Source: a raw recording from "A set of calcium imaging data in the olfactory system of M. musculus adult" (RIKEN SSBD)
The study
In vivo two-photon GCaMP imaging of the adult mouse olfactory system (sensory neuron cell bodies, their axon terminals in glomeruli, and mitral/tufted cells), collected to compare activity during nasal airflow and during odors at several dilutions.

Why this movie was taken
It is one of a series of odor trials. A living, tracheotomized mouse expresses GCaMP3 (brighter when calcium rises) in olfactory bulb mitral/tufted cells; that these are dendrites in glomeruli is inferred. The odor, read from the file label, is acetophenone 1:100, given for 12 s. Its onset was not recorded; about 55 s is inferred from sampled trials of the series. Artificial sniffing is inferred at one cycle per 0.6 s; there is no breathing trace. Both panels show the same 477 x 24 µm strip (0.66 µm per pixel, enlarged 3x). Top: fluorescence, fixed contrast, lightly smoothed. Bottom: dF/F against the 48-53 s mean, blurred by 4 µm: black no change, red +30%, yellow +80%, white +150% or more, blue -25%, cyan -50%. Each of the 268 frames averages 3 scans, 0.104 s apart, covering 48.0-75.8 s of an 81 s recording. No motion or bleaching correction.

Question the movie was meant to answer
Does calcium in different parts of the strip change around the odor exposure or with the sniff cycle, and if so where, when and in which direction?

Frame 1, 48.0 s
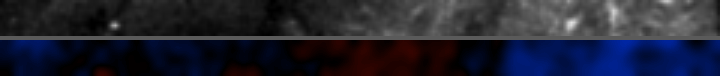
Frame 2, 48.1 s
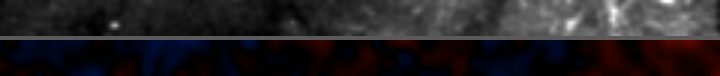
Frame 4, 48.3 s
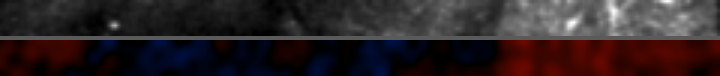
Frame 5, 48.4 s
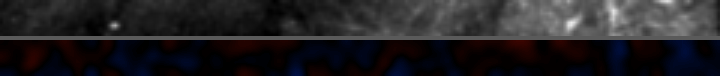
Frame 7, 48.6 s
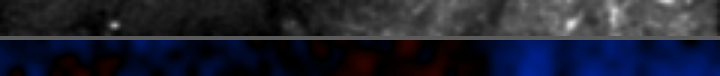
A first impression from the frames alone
A spontaneous, compartment-sized calcium event before odor, missed in the notes. At 49.6 s a coherent, sharply bounded patch of the dim stretch rises well above flicker, to roughly 15-25% judged from the map. It is absent in the sheet frames at 48.7 and 50.3 s. This territory has almost no visible sniff rhythm before odor and does not show the event in the other sampled sniffs. The patch starts at the same edge beside the bright spot as the later odor response but stops short of that response's far edge. A spontaneous shared burst of mitral/tufted dendrites, perhaps started by an external tufted cell and spread by gap junctions and glutamate spillover, would fit. The tufts are also in a high phase, so a sniff may have triggered it. The territory was visible as a unit before acetophenone reached it.

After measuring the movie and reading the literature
A brief smell-map unit flicker before odor
About six seconds before the odor response, one patch of nerve-cell branches in a mouse's smell centre brightened together for under half a second; the patch shows smaller shared flickers in the three other trials opened, and whether this one was truly spontaneous is not settled.

What could not be shown comes first. Whether this event was spontaneous cannot be decided: the first 48 s of each recording are missing, there is no valve or breathing trace, and the largest peak of this patch fell 6.2-7.0 s before the odor response in 4 of 4 trials (p 0.005, post hoc). A control region clusters as well (p 0.016), and the averaged alignment is not significant (p 0.12), so protocol linkage is a live rival, not a finding. No mechanism was tested.

What is seen is one event in four pre-odor records. A dim stretch beside the bright spot rose over two frames to 10% at 49.56 s and was near baseline by 49.9 s. All quadrants took part. The middle zone and dark gap did not, and the fitted shift was at most about 0.2 micrometres. Each frame averages three scans, and the rise spans four frames, so a one-scan fault cannot explain it. The colour map is blurred by 4 micrometres, which smooths the patch and softens its edges but cannot join 53 micrometres; the un-subtracted detector offset makes 10% a lower bound. The event is a tenth of the odor response.

The patch is probably one glomerulus: its left edge is the odor response's left edge, and it fluctuates together even without this event (left/right r 0.78), the correlation falling away where the odor response ends. So the territory is a unit before odor throughout the baseline, not only here.

The event looks like the largest of a family. The other three trials gave 6.2-7.9% peaks. One surrogate test calls it rare (p about 0.002); a stricter one gives p 0.036, one of 20 region-trials. One strong sniff is plausible, since the peak lies near this trial's mean sniff lag (65 against 46 degrees), but a sniff rhythm was detected in only 2 of 4 trials and peaks are not clearly sniff-locked.

An external-tufted ignition is possible, but slice depolarizations last seconds rather than under half a second. The short far edge is clear in one frame only (z -1.7 overall).

The nearest opened paper reports glomerulus-wide ongoing calcium fluctuations without odor (PMC13116878); only a single example in mitral/tufted dendrites is added. The source paper was not available. The finding is real in the pixels, smaller than stated, and ordinary unless the missing 48 s show otherwise.

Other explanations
1) Protocol-linked input (valve, flow change or odor leak before onset), about 20%. For: the largest peak of each of 4 of 4 trials lies -6.99 to -6.16 s from the odor response, span 0.83 s, circular-shift p = 0.005 (0.025 in recording time). Against: post hoc; control regions cluster too (left territory span 1.18 s, p = 0.016), so the test is liberal; trial-averaged alignment is not significant (p = 0.12 and 0.61); the strongly odor-responsive left territory is flat at this event, although it is 4-5% in trial 12 at that trial's peak. Records before 48 s would decide.
2) Distinct intraglomerular burst (external tufted start, gap junctions, spillover), about 10%. For: size and patch-wide rise. Against: under 0.5 s, while mitral long-lasting depolarizations in slices rise in about 0.75 s and decay in about 1.1 s (PMC5776129), and an indicator lengthens rather than shortens. No mechanism test possible here.
3) Motion, focus, laser flicker, particle or blood-volume change, about 5%. Against: flat neighbours and gap, fixed outline. Depth shift and local haemodynamics are not directly excluded.
4) Shot/detector noise, about 5%. Against: four consecutive frames, all quadrants. The milder test (p = 0.036) leaves some room for chance size, not for chance coherence.
5) Out-of-focus tufts or one cell, about 5%. Uniform filling over about 53 um argues against one process; one plane cannot test it.

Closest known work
Nearest opened: PMC13116878 (passages). Same: odor-free, glomerulus-wide calcium activity with ongoing fluctuations, elements of one glomerulus alike. Differs: awake mice, Twitch-2B, neurons generally, and strong suppression by anesthesia; no single-event analysis in the passages read. Left as new here: one sub-second example in M/T dendrites under artificial sniffing.
PMC5776129 (passages): spontaneous long-lasting depolarizations and bursts in slice mitral cells; electrical, slower.
PMC8664379 (passages): one external tufted cell occasionally evoked a glomerulus-wide depolarization; slice, evoked.
PMC7378796 (passages) and PMC6597857 (passages): sniff-linked baseline activity without odor; sniff averages or cell subsets, not single events.
PMC3610170 (passages): sniff-induced fluorescence rises in clean air, GCaMP2; wide-field signals.
PMC3459005 (passages): gap-junction mitral model.
PMC6175855 (passages): single-glomerulus optogenetic drive, not spontaneous.

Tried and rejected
Trial-averaged alignment: p 0.12 (odor), 0.61 (recording time). Timing of the largest peaks: p 0.005, post hoc, with a control region also at 0.016, so protocol linkage is kept as a rival. Sniff locking of 16 peaks: not clear. Motion, spot and gap controls: no matching change. Sub-boundary near x 213: not supported by resting correlation (0.76 both sides) or odor time courses (r 0.99). Positive control: adding the event to other trials exceeds the 5.7 threshold at 45, 45 and 44 of 58 positions, against uninjected maxima of 5.6, 5.5 and 4.9 before sniff removal: detection is good but the margin above ordinary peaks is small. One script failed on syntax and was rerun. Slow decline in the patch in 3 of 4 trials (-0.38 to -0.55 %/s) favours early peaks. True dF/F is not recoverable.

